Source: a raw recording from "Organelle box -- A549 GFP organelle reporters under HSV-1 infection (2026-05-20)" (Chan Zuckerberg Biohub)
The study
Live A549 human lung adenocarcinoma cells, each well carrying one GFP-tagged organelle marker, were left uninfected or given mCherry-tagged herpes simplex virus 1 (HSV-1) at MOI 3 and imaged on a spinning-disk confocal.

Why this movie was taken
It is one of 16 infected fields in well C2 with the MAP4 marker; well D2 (9 fields) is the uninfected control. The collection records organelle reporters, cell shape, virus signal and nuclei together over time. The field was not chosen for what it shows. Four panels of one field: top left, GFP-MAP4 (microtubules), a maximum projection that may not span the cells' whole depth; top right, label-free phase computed from brightfield, one plane; bottom left, the virus's mCherry, which fills infected cells, one plane; bottom right, Hoechst (DNA), one plane. Eight frames at 0, 3, 6, 9, 12, 15, 18 and 21 h after virus was added; 0.349 µm per pixel. Cells can move, divide or detach unseen between frames. Contrast is fixed, with gamma 0.7 for fluorescence; the brightest parts can saturate. Bleaching, drift and focus are uncorrected. Fields of one well may overlap and are not independent replicates.

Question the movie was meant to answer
Do the microtubule marker, cell shape, viral mCherry and nuclei change over 21 h after HSV-1 is added, and if so when and in which cells?

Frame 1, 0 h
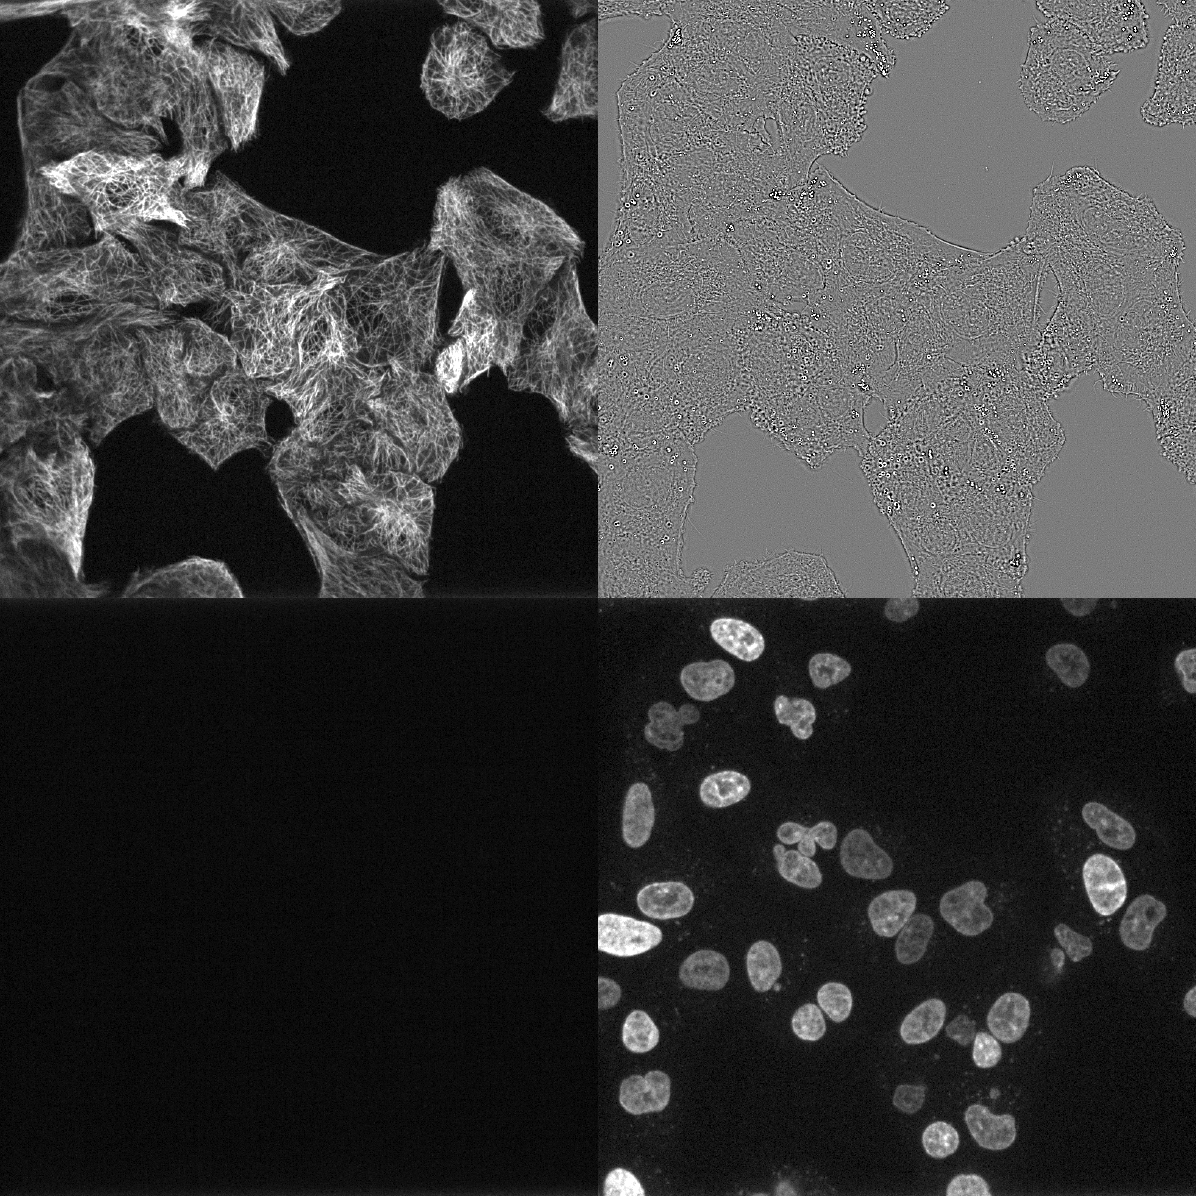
These A549 cells, an epithelial lung cancer line, form flat, joined islands, and each cell is held in shape partly by a microtubule array. MAP4 binds along the microtubule lattice and helps stabilise it, so GFP-MAP4 reports polymer but also how much marker each cell expresses. Microtubules normally carry organelles and vesicles between the cell centre and edge. From other work, HSV-1 capsids ride them inward by dynein, deliver DNA to the nucleus, and later infection disrupts the array and builds replication compartments that push host chromatin outward. The experiment asks when, and in which cells, virus-driven mCherry appears relative to changes in microtubules, cell shape and nuclei.

At 0 h no cell shows mCherry above background, as expected before viral gene expression; this cannot tell which cells have taken up virus. The cells are well spread, with fine filaments reaching their margins, some in dense swirls around the nucleus and others fanning from a bright focus, probably near the centrosome. A few much brighter cells probably express more marker or are thicker. Most nuclei are smooth ovals with textured chromatin and darker, probably nucleolar, areas. Several are already lobed or fragmented-looking, so such shapes later cannot be credited to infection by themselves.

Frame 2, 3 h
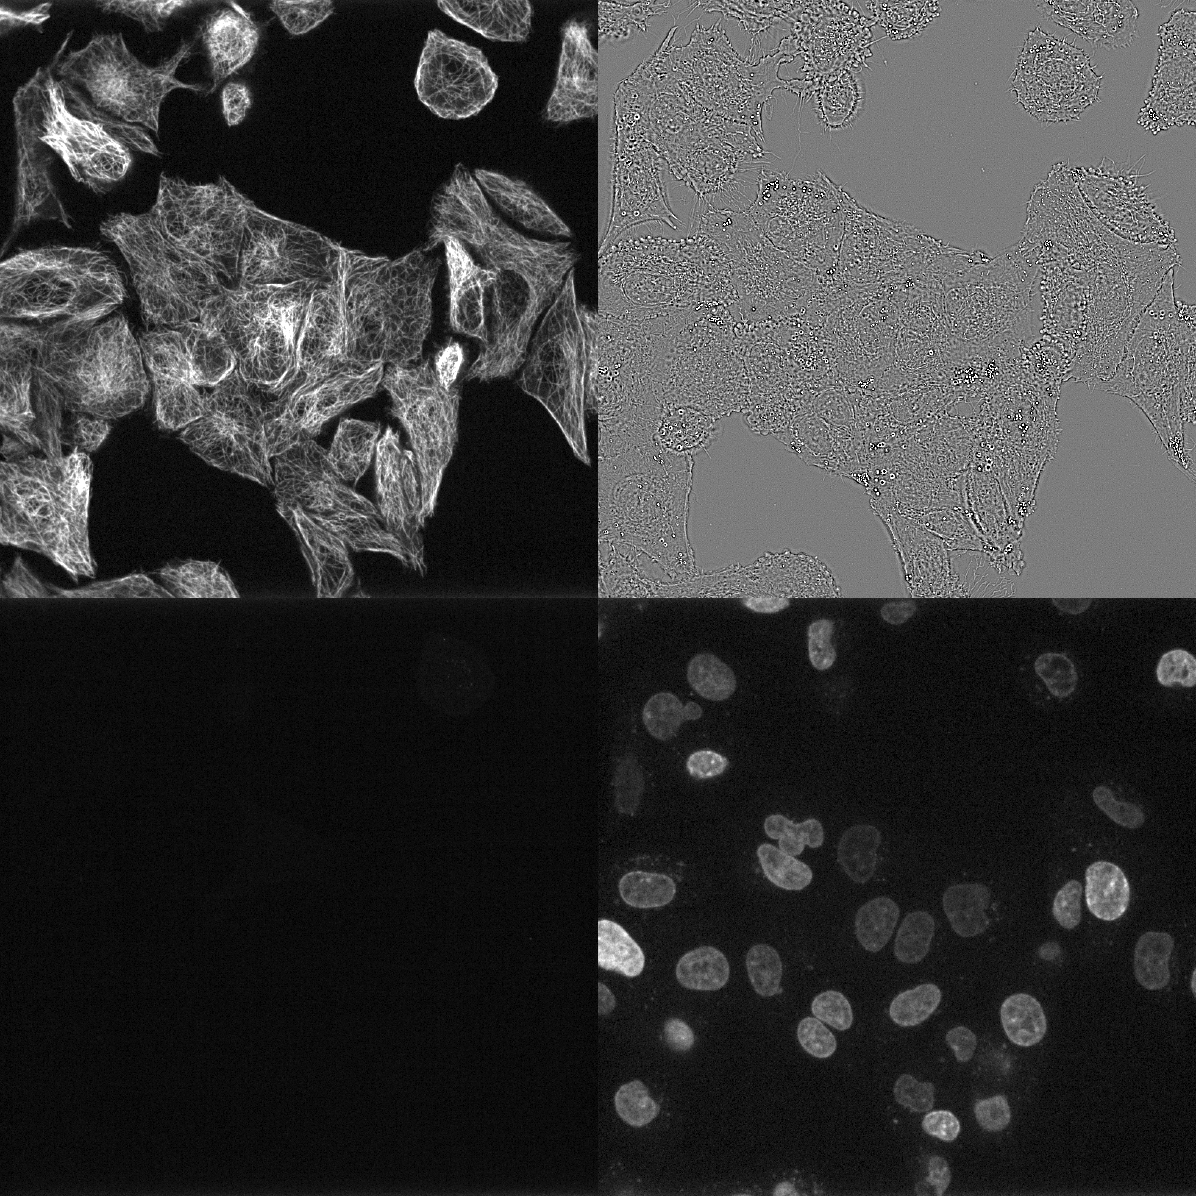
The first cells have begun making viral mCherry. The isolated cell near the upper right edge carries a faint fill matching its outline, and two others, a compact cell at the opened upper-left island and the upper cell of the central island, are barely above background. The isolated cell's microtubules have changed too, from a dense mesh to longer, sparser filaments with a bright band along a smoother margin, and its Hoechst shows a brighter rim around a darker interior. That pairing fits early viral takeover of the nucleus, with chromatin probably starting to move outward, but one cell and one optical plane cannot settle it.

Cells without clear mCherry are changing as well. The upper-left island has opened, leaving narrowed cells with thin tethers and some compact, rounded ones, while the central island stays joined and its small gap has closed. Several arrays now curve around a nucleus-sized clearing. Uninfected cells at this time remain broadly spread, so undetected infection or a response to virus entry is more likely than handling alone, though the wells may differ. Many nuclei look dimmer and smoother; uninfected nuclei in focus have not dimmed, which argues against bleaching but leaves a focus shift possible.

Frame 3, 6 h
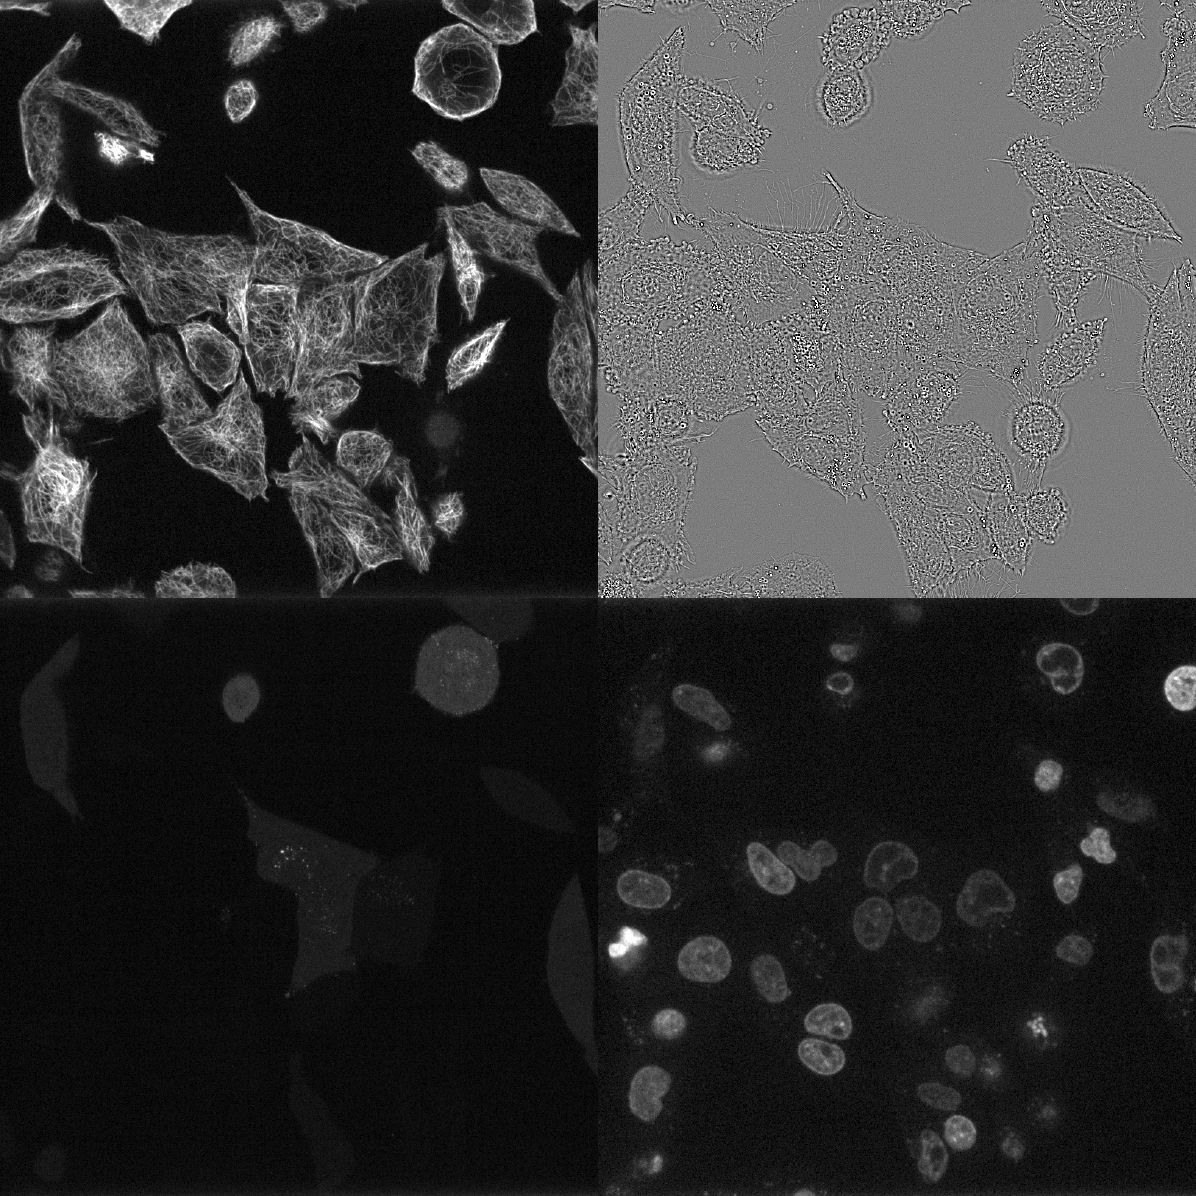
Viral gene expression has now spread to several cells, and nuclear takeover tracks it closely. The first mCherry-positive cell is much brighter; its microtubules have largely withdrawn into a marginal ring, with only a few filaments crossing the interior, and its Hoechst is a sharp rim around dark areas. This strengthens the earlier reading that replication compartments are pushing host chromatin outward. Similar rims appear in the small round positive cell and the two adjoining positive cells of the central island. Those island cells still keep dense microtubule meshes, so here chromatin is reorganised before the array is clearly lost. mCherry puncta have appeared in both, about half of them within the nuclear outlines, so part of the viral product is probably collecting inside nuclei.

The islands are also breaking up. Many cells without detectable mCherry have narrowed or rounded, so junctions and adhesion are weakening there too, perhaps from infection below detection or general stress. One such cell has a microtubule ring but no visible nucleus, so a ring alone does not identify infection. A rounded, mCherry-negative cell with clumped DNA and diffuse MAP4 is still tethered by radiating retraction fibres, as in mitosis, though it could instead be dying.

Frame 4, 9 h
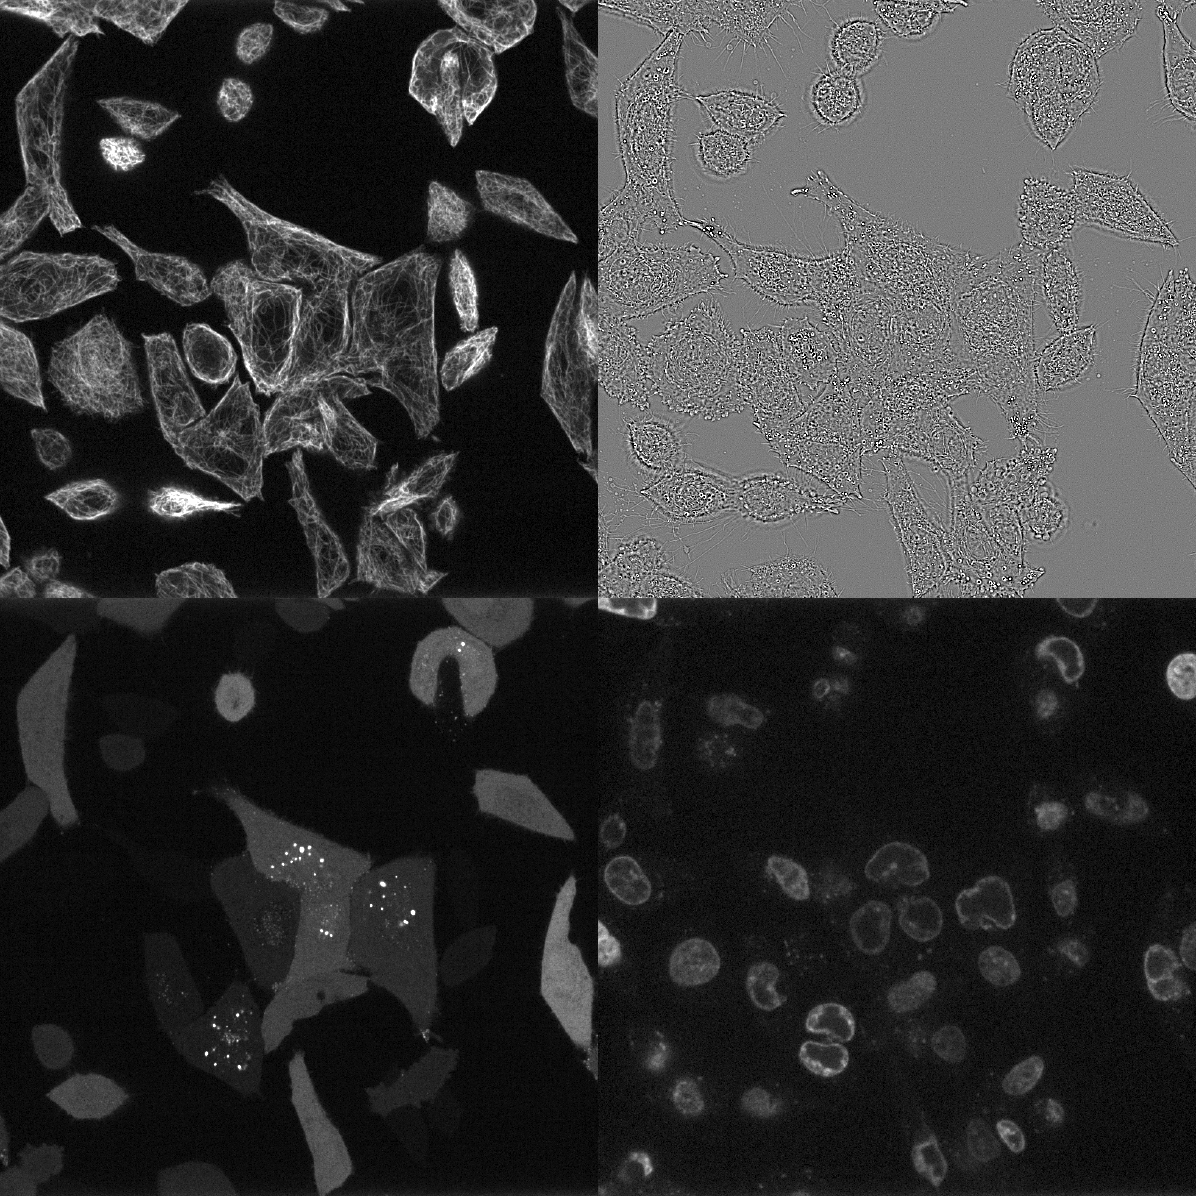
Viral gene expression is now widespread: most of the central island and many outlying cells contain mCherry. In the triangular island cell, two nuclei that already had patchy rims at 6 h, before mCherry was detectable, now have sharp rims and dark interiors, so some mCherry-negative cells were indeed infected. mCherry puncta have grown in several island cells, and nearly all the brightest lie inside the rimmed nuclei. That points to viral protein or capsid assemblies in the replication area more than to lysosomes.

Microtubules are reorganising too, but not in step with mCherry. The triangular cell's mesh has thinned around a small aster, probably at the centrosome, while a dim neighbour has a thick marginal band and a brighter one keeps its mesh. A small mCherry-negative cell with no visible nucleus still has a complete ring.

The first positive cell is now a horseshoe with a crescent nucleus, a mCherry-poor cell probably wedged into its notch. Beside the central island, a broad cell with little mCherry has shrunk to a tailed spindle. The clumped-DNA cell is no longer recognisable. The right island cell now reaches the ground it held and contains a second, textured, unrimmed nucleus under even mCherry, so the rounded cell may have respread and fused with it, divided, or detached.

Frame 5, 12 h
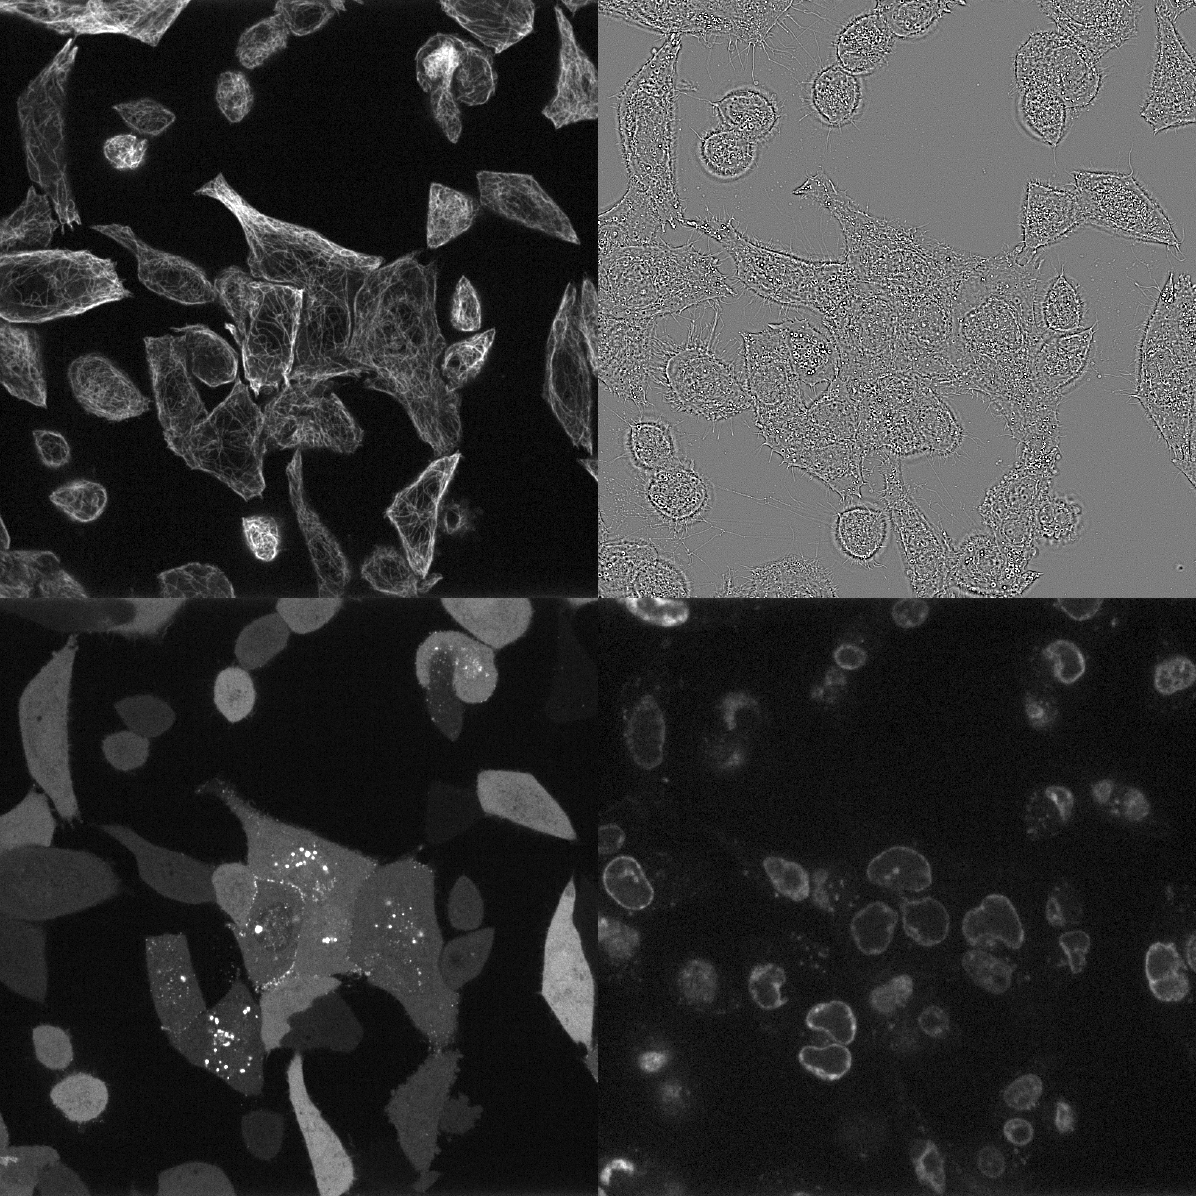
Viral gene expression keeps recruiting cells, now mostly latecomers. The broad cell at the left edge and the tailed cell beside the island contain dim mCherry, and the left-edge nucleus has a sharper rim and emptier interior. The cell wedged into the first positive cell is also faintly positive, supporting the reading that it is a separate cell. Island nuclei hold their rims, so the chromatin rearrangement persists, while the right cell's second nucleus is still textured.

Microtubules still follow different courses. The tall left cell's array has thinned to sparse filaments, and the positive lower-right cell has coarse bundles along its edges, while other island cells keep meshes. In the central island cell, mCherry puncta now trace the margin; these could be vesicles or virus at contacts, but the label cannot say. They form a second population, since most of the brightest island puncta remain inside nuclei.

Rounding can precede detectable mCherry: a broad negative cell has shrunk to an oval, leaving retraction fibres, with no clear nuclear rim. The small mCherry-negative ringed cell keeps its marginal band while its interior thins, so that array can persist without detectable viral expression.

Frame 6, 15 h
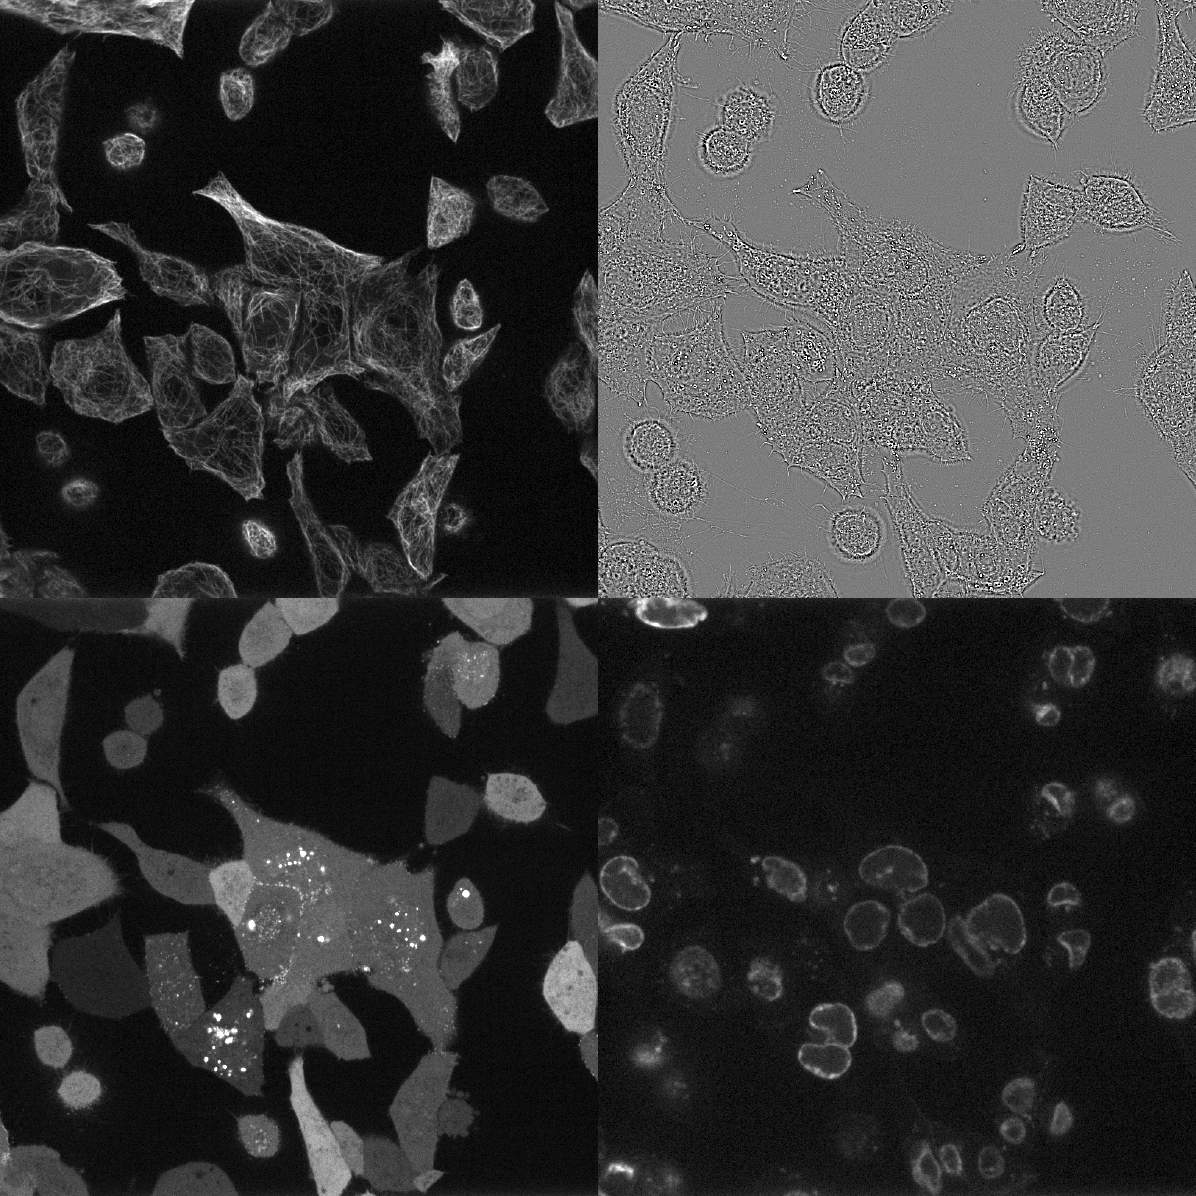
By 15 h the remaining latecomers are expressing viral protein more strongly. The left-edge cell has brightened about threefold, the four-sided cell near the right edge has gone from near background to clear mCherry, and the round cell below the island, already dimly positive at 12 h, is now several times brighter and holds puncta.

Retraction is not always terminal: the oval cell with retraction fibres has respread into a polygon with a filament mesh, and it now has dim mCherry but still no clear nuclear rim. It was therefore probably infected when it rounded, although its recovery means the rounding need not have been a viral end stage. In contrast, the elongated positive cell near the right edge has contracted to an oval holding mCherry-free, probably vacuolar, spots. The first positive cell has lost its horseshoe shape and separated partly from its neighbour.

In the island, the upper and right cells differed sharply in mCherry at 12 h but now nearly match, their border fading. They may have fused, as some HSV-1 strains cause, but rising expression on one side could also explain it, and a MAP4-poor line still divides their arrays. The right cell's second nucleus has flattened against the first and is clearing inside, as if the same infection has now reached it.

